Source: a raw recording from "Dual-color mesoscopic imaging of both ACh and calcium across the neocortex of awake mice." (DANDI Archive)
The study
The authors image acetylcholine and neuronal calcium together across the dorsal neocortex of awake C57BL/6J mice, head-fixed but free to run on a wheel, and relate both to behavioural state. Sensors were delivered by neonatal viral injection; adults are imaged through the intact skull.

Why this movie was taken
It is one of many recordings (spontaneous, gratings or air puffs), not selected for its content. Left panel: ACh3.0 (extracellular acetylcholine); right: simultaneous jRCaMP1b (neuronal calcium). Both hemispheres, anterior up (may be rotated or mirrored), midline masked. Grey is haemodynamically corrected dF/F: ACh -1.2 to +1.6%, calcium -1.9 to +3.0%. 200 frames, 0 to 59.7 s, about 0.3 s apart, each averaging three 10 Hz frames, smoothed; single cells unresolved, scale not recorded. Small gratings (20 degrees, 2 Hz), 2 s each, start at 3.9 (2% contrast), 10.9 (50%), 17.9 (100%), 25.0 (100%), 32.0 (50%), 39.0 (5%), 46.1 (100%) and 53.1 s (100%). Locomotion is scored 29.8-33.0 s, with slight wheel movement later. Pupil area is 32-48% of session median until 27 s, 112% at 27-30 s, about 290-390% at 30-48 s, then falls to about 200%.

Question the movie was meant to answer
Do acetylcholine and calcium signals change with the gratings or behavioural state, where and when, and do the two panels match?

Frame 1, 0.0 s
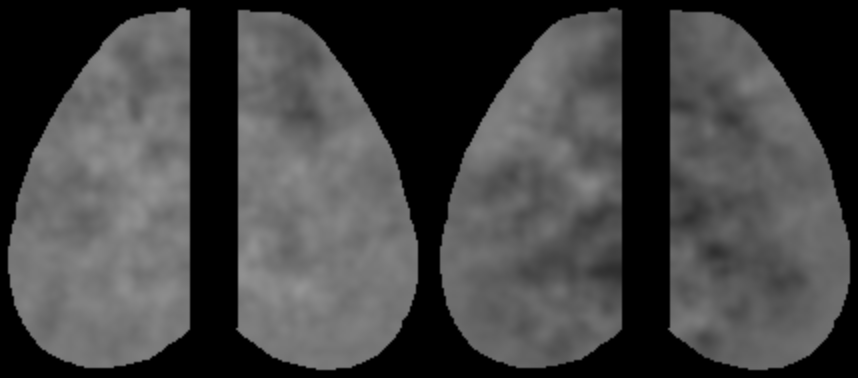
The dorsal neocortex of an awake mouse is seen here through two reporters in the same tissue. ACh3.0 brightens when acetylcholine binds it outside cells, and jRCaMP1b brightens when calcium enters spiking neurons and their processes, so each patch sums many cells and much neuropil. Frontal and motor areas lie anteriorly, somatosensory areas laterally, retrosplenial cortex along the midline and visual cortex posteriorly. From other work, most cortical acetylcholine comes from basal forebrain axons, whose firing rises with arousal and locomotion, whereas gratings reach visual cortex through the retina and thalamus. The recording can therefore test a local sensory drive against a broad change of state.

At this moment the mouse is still, no grating has appeared, and its pupil is well below the session median, which suggests low arousal. Acetylcholine sits near its baseline and is fairly even, apart from slightly lower frontal patches, clearest in one hemisphere. Calcium is patchier, with lower activity in medial and posterior-medial cortex of both hemispheres and relatively higher signal in anterolateral cortex. That is probably ongoing spontaneous activity, which in quiet mice is often bilateral. The calcium pattern has no clear match in acetylcholine, but a single frame cannot separate a stable difference from a passing fluctuation.

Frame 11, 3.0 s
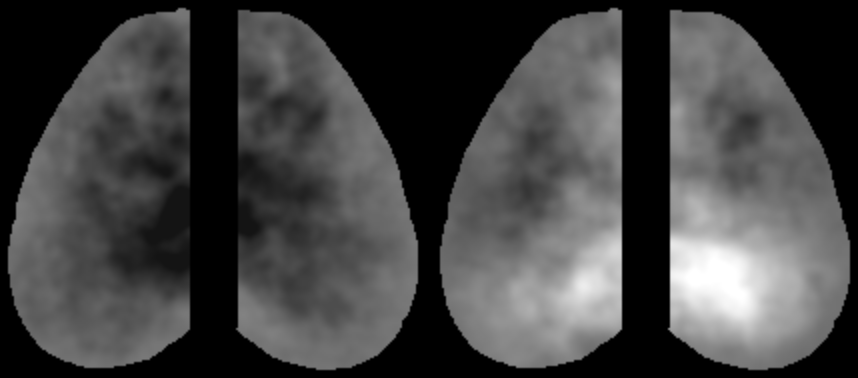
Before any grating appears, neurons in posterior cortex of both hemispheres alternate between spontaneous bursts and a lull. A first burst peaks at 1.8 s across retrosplenial, parietal and visual cortex (about +1.7% posteriorly) and is largely over by 2.1 s. At 2.7 s calcium plunges in medial central, retrosplenial and parietal cortex, then at 3.0 s a second burst brings posterior medial cortex near the top of the range, more strongly in one hemisphere. Callosal links or shared thalamic input could synchronise the two sides, as in slow rhythms of quiet mice with small pupils. The low posterior-medial calcium at 0.0 s was therefore a passing fluctuation. Swings from trough to peak within 0.3 s are very fast, and residual correction error may exaggerate them.

The acetylcholine signal barely joins the first burst. It then falls along medial cortex from 2.4 s and reaches the display floor near the midline by 2.7 s, together with calcium, but stays there while calcium bursts at 3.0 s. The two signals therefore first fall together and then part, and the trough extends well anterior to the burst. Reduced cholinergic release at low arousal is possible, but residual blood absorption near midline vessels could also contribute.

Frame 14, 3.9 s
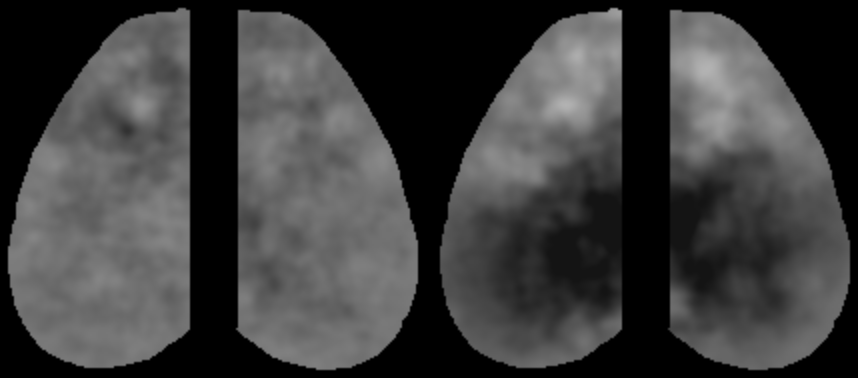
Posterior cortical neurons pass from the spontaneous burst, through one more brief rise, into a bilateral lull. Calcium returns to mid-range by 3.3 s, then rebounds on both sides at 3.6 s along retrosplenial and frontal midline cortex, at about half the posterior peak seen at 3.0 s. By 3.9 s it has dropped to the display floor across retrosplenial and neighbouring medial parietal and visual cortex, while frontal and motor cortex remains modestly active. Neurons that fired together may now be falling silent together, as in the down states of quiet mice in other work. However, jRCaMP1b loses half its signal in about 0.5 s in mouse visual cortex [PMC4846379], so a retrosplenial fall of almost 3% within one 0.3 s step is too fast for the sensor alone, and residual correction error probably deepens it. The faint, small 2% grating is only starting, so it is unlikely to have caused so broad a drop.

Acetylcholine stays low medially at 3.3 s, then mostly recovers by 3.6 s and remains near baseline while calcium falls. So brief a trough fits a short fluctuation better than a lasting change of arousal, and its swift recovery is hard to explain by slow blood-volume changes alone. The two signals again do not match.

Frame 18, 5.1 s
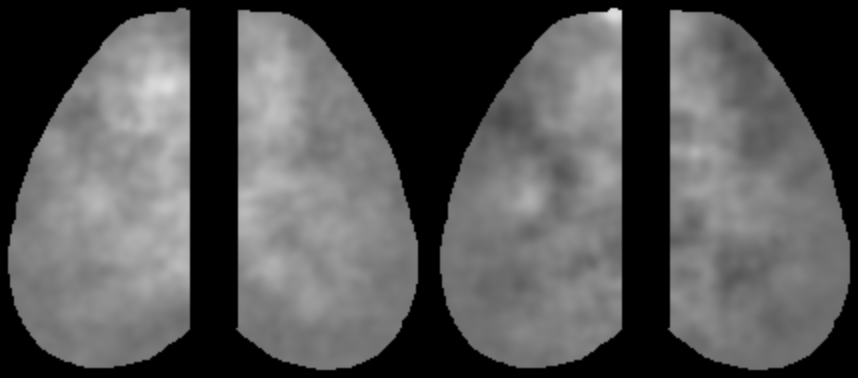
Posterior cortical neurons leave the lull in two steps and then resume activity together. Calcium partly recovers at 4.2 s, falls back to the display floor across retrosplenial and medial parietal-visual cortex at 4.5 s, then rises sharply by 4.8 s. That rise extends forward along the midline into medial motor cortex, where it is strongest, and has settled near mid-range by 5.1 s. Alternating network silence and firing, as in the slow rhythms of quiet mice, could explain this. The repeated fast drops remain suspicious for so slow a sensor, so residual correction error may contribute.

Acetylcholine now partly follows: it dips mildly in frontal and medial cortex at 4.5 s, then rises modestly above baseline by 5.1 s, most in one frontal area, while calcium is already subsiding. A brief basal forebrain release is possible, but a shared optical fluctuation could also link the channels. The 2% grating is on, yet no focal visual-cortex response stands out.

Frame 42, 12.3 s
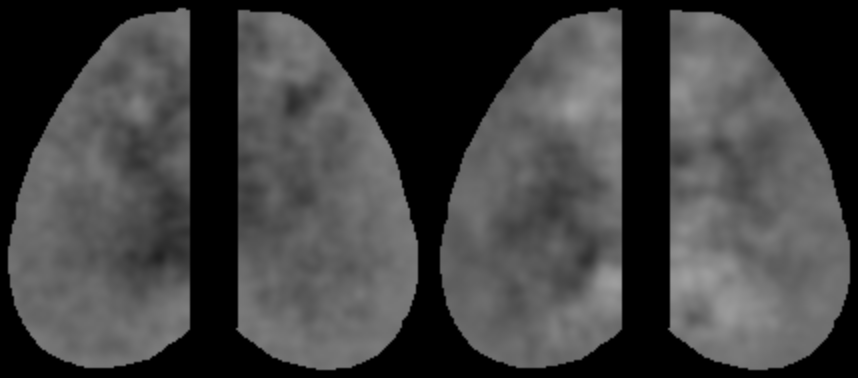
Acetylcholine surges across both hemispheres between the first two gratings, while the mouse is still and its pupil small, and neurons fire and then fall silent with it. After a broad dip at 6.0-6.6 s, acetylcholine nears the display ceiling at 7.5 s across medial central and retrosplenial cortex, less strongly in frontal cortex, then drains to baseline by 8.4 s. Calcium rises at the same moment, most in retrosplenial cortex (about +1%), but drops into a deep bilateral lull at 8.1-8.4 s before partly recovering by 8.7 s. So wide a rise would fit a brief volley from basal forebrain axons without overt arousal; in other work facial twitches accompany brief phasic acetylcholine [PMC13251989], and the face is not scored here. Movement or blood signals may also contribute.

Posterior neurons burst again at 10.5 s, before the 50% grating and more strongly in one hemisphere, and sink into another lull by 11.7 s while the grating is on. Acetylcholine rises in posterior-medial cortex at 11.1 s and falls below baseline medially by 12.0-12.3 s. At 12.3 s posterior-medial calcium is moderately raised, mostly in the hemisphere that burst at 10.5 s. A visual response is possible, but these changes fall within the spontaneous range.

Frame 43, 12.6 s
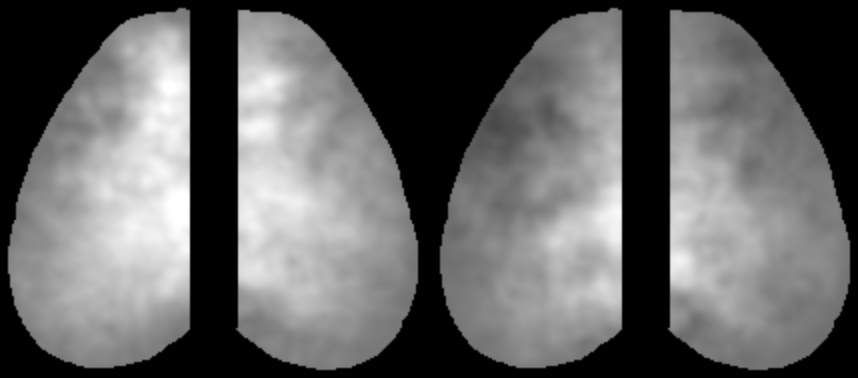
Acetylcholine swings from below baseline to near the display ceiling within 0.3 s, in both hemispheres, along a medial band from frontal and motor cortex back to retrosplenial cortex. Lateral cortex rises less, and the most posterior medial cortex stays nearest baseline. ACh3.0 can rise this fast, so a synchronous volley from basal forebrain axons is possible, echoing the 7.5 s surge, again in a still mouse with a small pupil. The midline focus and the single step also suit brain movement or residual correction error.

Neuronal calcium rises at the same moment but more narrowly, peaking near +1.8% in retrosplenial cortex and extending into medial parietal cortex, while anterolateral cortex stays low in one hemisphere. The maps therefore overlap posteromedially but not frontally. As at 7.5 s, acetylcholine and calcium peak together.

The 50% grating has been on for about 1.7 s. The posterior calcium patch seen mainly in one hemisphere at 12.3 s is not fading but is overtaken by this wider rise, which reaches the matching site in the other hemisphere too. So broad and symmetrical an event, centred outside primary visual cortex, is probably a spontaneous network event rather than a visual response.

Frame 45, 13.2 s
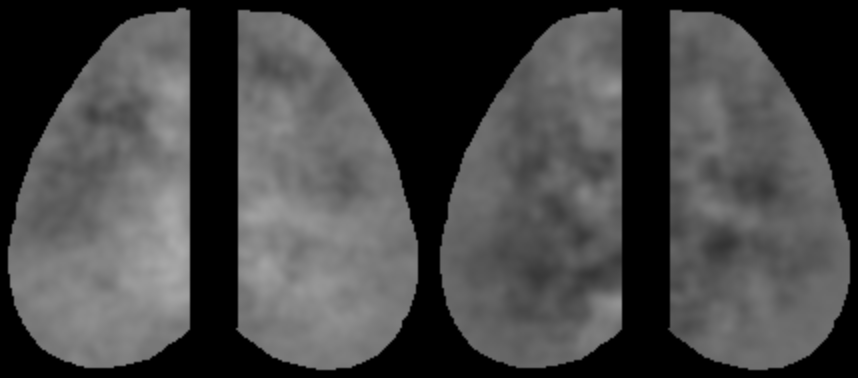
Acetylcholine falls back almost as abruptly as it rose. Its medial surge is already much weaker at 12.9 s, and by 13.2 s most cortex is near baseline, with a slight residual rise in posterior-medial cortex and values below baseline in anterolateral cortex of one hemisphere. If basal forebrain axons did release a volley, it was brief and left no sustained cholinergic tone, consistent with a still mouse and a small pupil. More than half the medial signal is lost in 0.3 s. That is quick for clearance and sensor unbinding together, but also quicker than blood-volume changes usually are, so brief movement or correction error is the likelier contaminant.

Neuronal calcium falls too, losing its broad retrosplenial-parietal peak by 12.9 s and dropping patchily below baseline in medial and central cortex by 13.2 s, probably another lull after co-firing, as followed the 7.5 s surge. Only small spots stay raised, notably at the posterior midline of one hemisphere. The channels therefore fall together but end in different patterns. The 50% grating ended at about 12.9 s, yet the calcium loss is mostly outside posterior visual cortex, so its offset is unlikely to explain it.

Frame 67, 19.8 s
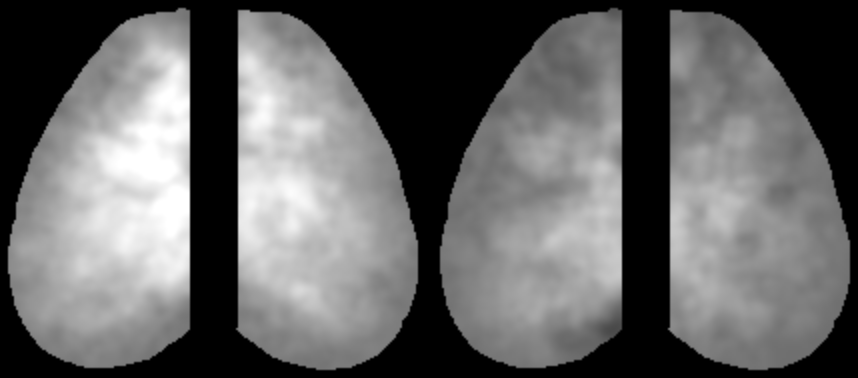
Acetylcholine surges again by 19.8 s, reaching the display ceiling across medial frontal, motor, central and retrosplenial cortex of both hemispheres, more strongly in one, while the most posterior visual cortex rises least. It was below baseline frontally and medially until 19.2 s. A basal forebrain volley is plausible, perhaps a brief orienting response because the 100% grating has been on for 1.9 s. However, the 7.5 s surge had a similar spread without a grating, and the pupil stays small, so chance timing, a facial twitch or movement signals remain possible.

Before this, neurons keep alternating between silence and firing: bilateral lulls at 13.8, 15.3 and 18.0 s are separated by frontal activity at 14.1 s and a broad burst at 15.6 s. The 18.0 s lull is the deepest and begins as the grating starts, so it is probably spontaneous. Acetylcholine makes only small rises at 16.5 and 17.1 s.

At 18.6 s calcium is slightly raised in lateral posterior cortex of one hemisphere but not the other, a possible but weak response to the grating. By 19.8 s it is raised with acetylcholine in retrosplenial, medial parietal and central cortex (up to about +1.5%), so the panels share a medial focus, though calcium stays near baseline frontally.

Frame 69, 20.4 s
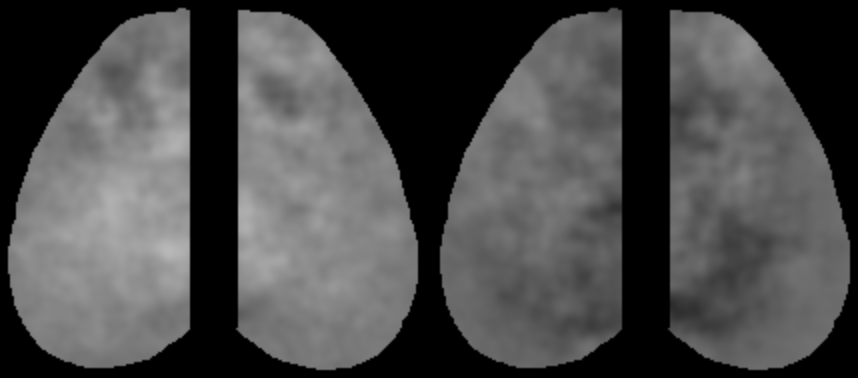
Acetylcholine drains away across both hemispheres in a graded decline: at 20.1 s medial cortex is still moderately raised, and by 20.4 s most cortex is only slightly above baseline, with matching frontal patches just below it. As after the earlier surges, no sustained cholinergic tone follows, which fits a still mouse with a small pupil. Brief basal forebrain release followed by enzymatic breakdown could produce a decline spread over 0.6-0.9 s, although optical contamination is not excluded.

Neuronal calcium falls first. Its medial rise is largely gone by 20.1 s, and by 20.4 s neurons enter another lull in medial frontal, retrosplenial and parietal-visual cortex, deeper in one hemisphere, while lateral cortex stays near baseline. This repeats the co-firing and lull sequence seen around 12.6-13.2 s. The 100% grating ended at about 19.9 s, but the lull also reaches frontal cortex, so loss of visual drive alone is unlikely to explain it.

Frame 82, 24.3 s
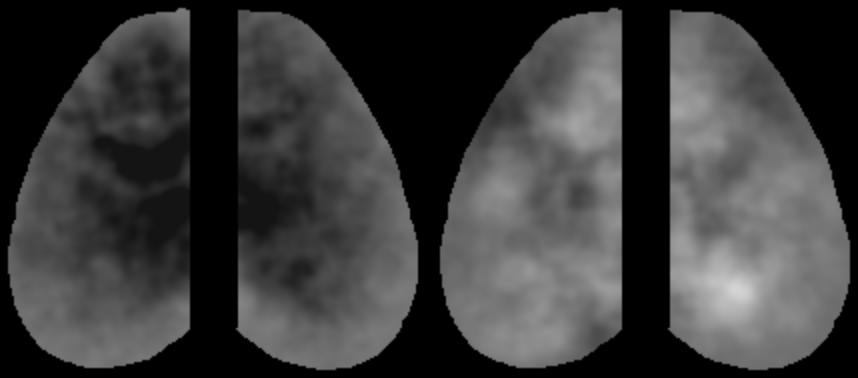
Neurons leave their lull in a halting sequence while acetylcholine drains away. Calcium falls further in medial parietal-visual cortex by 22.2 s, a posterior patch in one hemisphere brightens at 22.8 s, and firing recovers broadly by 23.4 s. It collapses again at 24.0 s, most in medial central and retrosplenial cortex, then returns at 24.3 s, strongest in a posterior patch of the same hemisphere, near the 22.8 s site and probably visual or parietal. No grating is on, so a focal posterior rise can be spontaneous, which sets a stricter standard for calling later ones visual responses, at least in this hemisphere.

The acetylcholine signal drifts down from 20.4 to 23.7 s, first frontally and then along medial cortex. By 24.3 s it has plunged to the display floor across medial motor, central and retrosplenial cortex, sparing posterior visual and far lateral cortex. Both signals fall together at 24.0 s and part at 24.3 s, as they did at 2.7-3.0 s. The slow phase could reflect fading basal forebrain release at low arousal. The final plunge, within 0.6 s, is harder to explain by clearance and sensor unbinding, and its midline focus suggests an added optical contribution.

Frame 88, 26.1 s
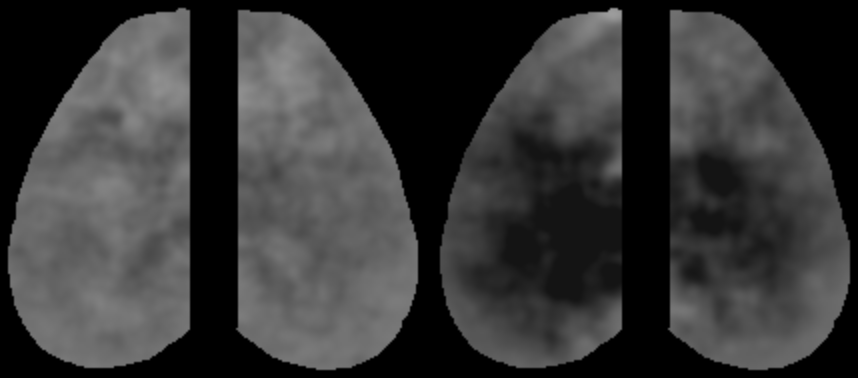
Acetylcholine stays in its medial trough for over a second while neuronal calcium swings widely, so the two signals uncouple again. The trough holds until 25.5 s, then fills within 0.3 s in both hemispheres and stays near baseline at 26.1 s. Renewed basal forebrain release, perhaps prompted by the 100% grating that began at 25.0 s, is possible, but it would only restore baseline, and the pupil is still small. So abrupt a reset also keeps movement or correction error plausible.

After a dip at 24.6 s, neurons surge at 24.9 s in retrosplenial, parietal-visual and medial frontal cortex, strongest in the posterior patch active at 24.3 s. The grating can only just have started, and the surge is too widespread, and too quickly over by 25.2 s, to credit to it; it resembles the spontaneous 3.0 s burst in the same posterior cortex. Frontal and central activity drops further at 25.5 s, while posterior midline cortex stays raised to 25.8 s and could include a visual response. By 26.1 s, with the grating still on, retrosplenial, parietal and central neurons enter a deep lull, deeper in one hemisphere, while frontal cortex is less affected. Spontaneous network dynamics probably still dominate.

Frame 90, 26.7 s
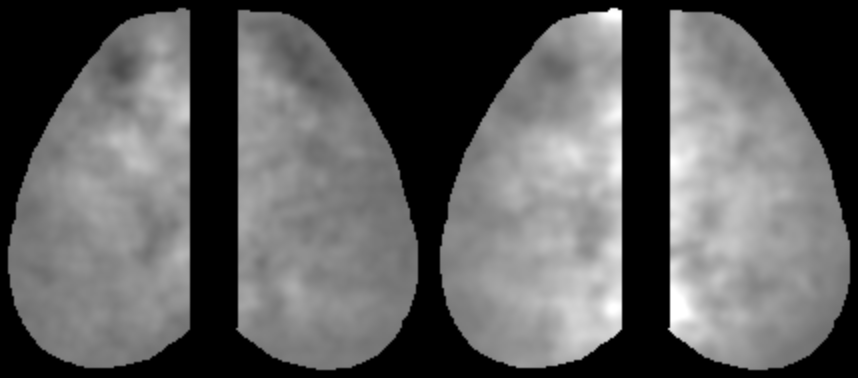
Neurons leave the deep lull together and resume firing across the dorsal cortex of both hemispheres. Calcium is back near baseline by 26.4 s, with the midline edge of medial frontal cortex and a posterior midline spot already raised. By 26.7 s activity is broadly above baseline and strongest along the whole midline, from frontal to retrosplenial and medial visual cortex. Rebound from a shared down state, spread through callosal or thalamic links, fits this lull-to-burst sequence. The 100% grating is still on, but so wide a rise is not a focal visual response.

Acetylcholine dips slightly at 26.4 s, then rises modestly by 26.7 s, mainly in medial frontal and central cortex of one hemisphere, while anterolateral frontal patches stay low on both sides. The signals now rise together, but unequally. The pupil widens only after 27 s, so early arousal is possible, though similar bursts occurred without it. The midline emphasis and steep steps still allow residual vascular or movement signals.

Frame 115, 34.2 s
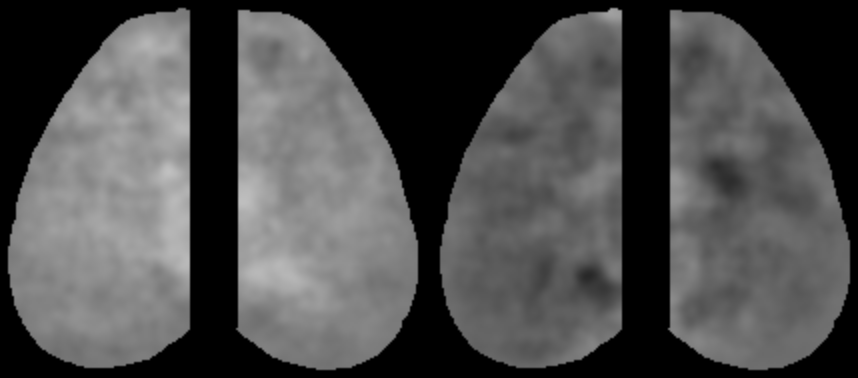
The cortex shifts into an aroused state about 3 s before scored running, and both signals now stay raised for some 7 s. Calcium climbs to about +1.8% averaged over dorsal cortex at 27.3 s, led by central, retrosplenial and parietal neurons on both sides; by 28.2-28.5 s it is strongest in anterolateral, probably sensorimotor, cortex of both hemispheres. It eases by 29.7 s, brightens posteriorly at 30.3 s, surges broadly again at 30.9 s just after running starts, and stays above baseline until 33.6 s. This outlasts every quiet-state burst.

Acetylcholine rises everywhere by 27.3 s, then concentrates in frontal and motor cortex, near the display ceiling to 29.1 s and clearly raised until 33.0 s. Basal forebrain axons probably fire with this arousal; in other work ACh3.0 signals at running onset exceed blood-related ones [PMC12119086]. It drops to baseline as running ends (33.6-33.9 s) and rebounds mildly at 34.2 s, when calcium falls below baseline. The panels therefore match in timing, but acetylcholine is more frontal.

The bright posterior midline calcium is present from 28.8 s, before the 50% grating at 32.0 s, so it is no clear visual response. Matching, sharp-edged posterior bands at 30.6 s may reflect movement.

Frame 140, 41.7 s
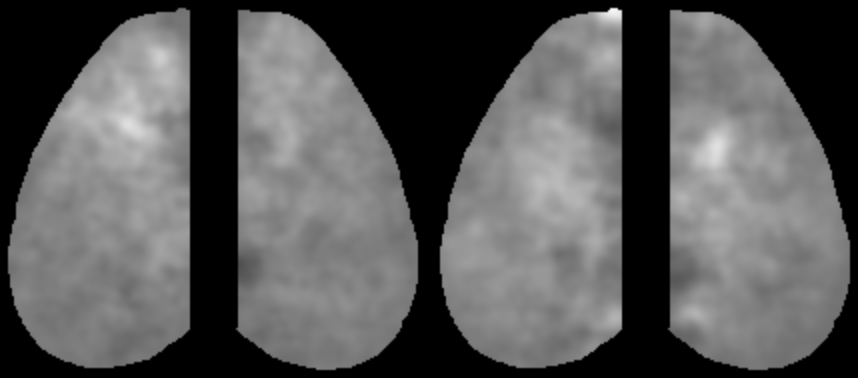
Acetylcholine keeps fluctuating while arousal stays high, now mainly in frontal and motor cortex. It rises sharply at 34.5 s, after running has ended, and again at 35.4 s, dips below baseline at 36.6 s, rises broadly at 37.5 s and sinks frontally at 38.4 s. At 39.0 s it returns in central and medial cortex first, then favours frontal cortex from 39.3 to 40.8 s; by 41.7 s a frontal patch persists mostly in one hemisphere. Repeated basal forebrain release favouring frontal cortex is plausible, and the dips show that a wide pupil does not hold acetylcholine steadily high.

Calcium now drifts over seconds instead of reversing between frames as it did at small pupil. Neurons are active at 35.1-36.0 s, most strongly in central and retrosplenial cortex, then sink into a broad bilateral trough, deepest at 39.3 s, just as frontal acetylcholine climbs. Such a trough under a wide pupil weakens quiet-state down states as the explanation for every lull; cholinergic suppression or blood-volume changes after running are possible.

By 40.5 s calcium recovers broadly, and by 41.4-41.7 s central cortex is raised on both sides, with a focal peak in one hemisphere. The 5% grating began at 39.0 s, but no visual-cortex focus stands out.

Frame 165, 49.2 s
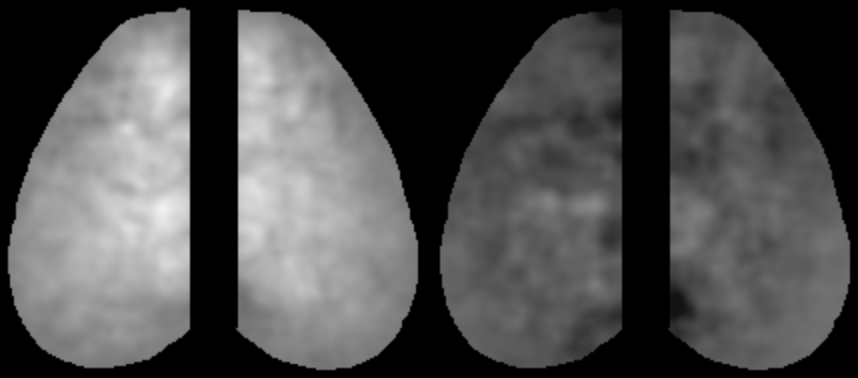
Neuronal calcium swings slowly while the pupil is wide, with troughs at 39.3, 44.4 and 49.5 s and peaks at 41.4 and 46.5 s, and acetylcholine surges on its own, quicker schedule. At 43.8-44.1 s acetylcholine rises broadly, then lingers frontally as calcium reaches its trough. At 49.2 s it rises from medial frontal to retrosplenial cortex while calcium is low. Cholinergic suppression, through muscarinic receptors or inhibitory interneurons, is one possible link, but calcium had been falling since 42.3 s before the first rise and was already deep by 48.6-48.9 s before the second. Acetylcholine therefore did not start these troughs, though it may prolong them. Residual blood-volume error of opposite sign in the two channels could also contribute.

Between troughs, neurons surge from 45.3 to 45.6 s in central, medial and retrosplenial cortex while acetylcholine stays raised only frontally. That surge preceded the 100% grating at 46.1 s. During the grating, however, posterior visual-parietal calcium stays near +1.4-1.7% in one hemisphere until 47.4 s, well above its partner (about +0.8-1.1%), while central cortex fades by half. It falls at 47.7 s. This is the best candidate visual response so far, riding on a spontaneous surge and unproven from one trial.

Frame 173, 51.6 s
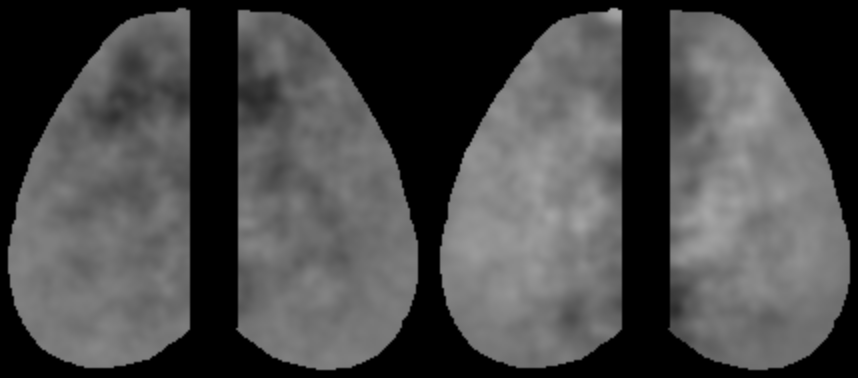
Acetylcholine withdraws first from central and posterior cortex, and only later from frontal cortex, as the pupil shrinks after 48 s. It is still high and frontally focused at 49.5 s. By 50.1 s the posterior two-thirds of both hemispheres are at or slightly below baseline, while bilateral frontal-motor patches stay raised. These fade by 50.7 s and end below baseline at 51.6 s. Separate groups of basal forebrain axons could release on different schedules, although the fast posterior drop may include optical error.

Neuronal calcium follows a different course: at 50.1 s frontal neurons are already recovering where acetylcholine remains high, whereas retrosplenial and parietal-visual neurons sink deeper where it has fallen. This weakens the immediate local suppression and simple opposite-sign blood error I suggested at 49.2 s; delayed suppression remains possible. Calcium then recovers broadly by 50.7 s and is modestly raised in central and parietal cortex at 51.6 s, with no grating on. Medial frontal calcium stays low, partly matching the acetylcholine dip.

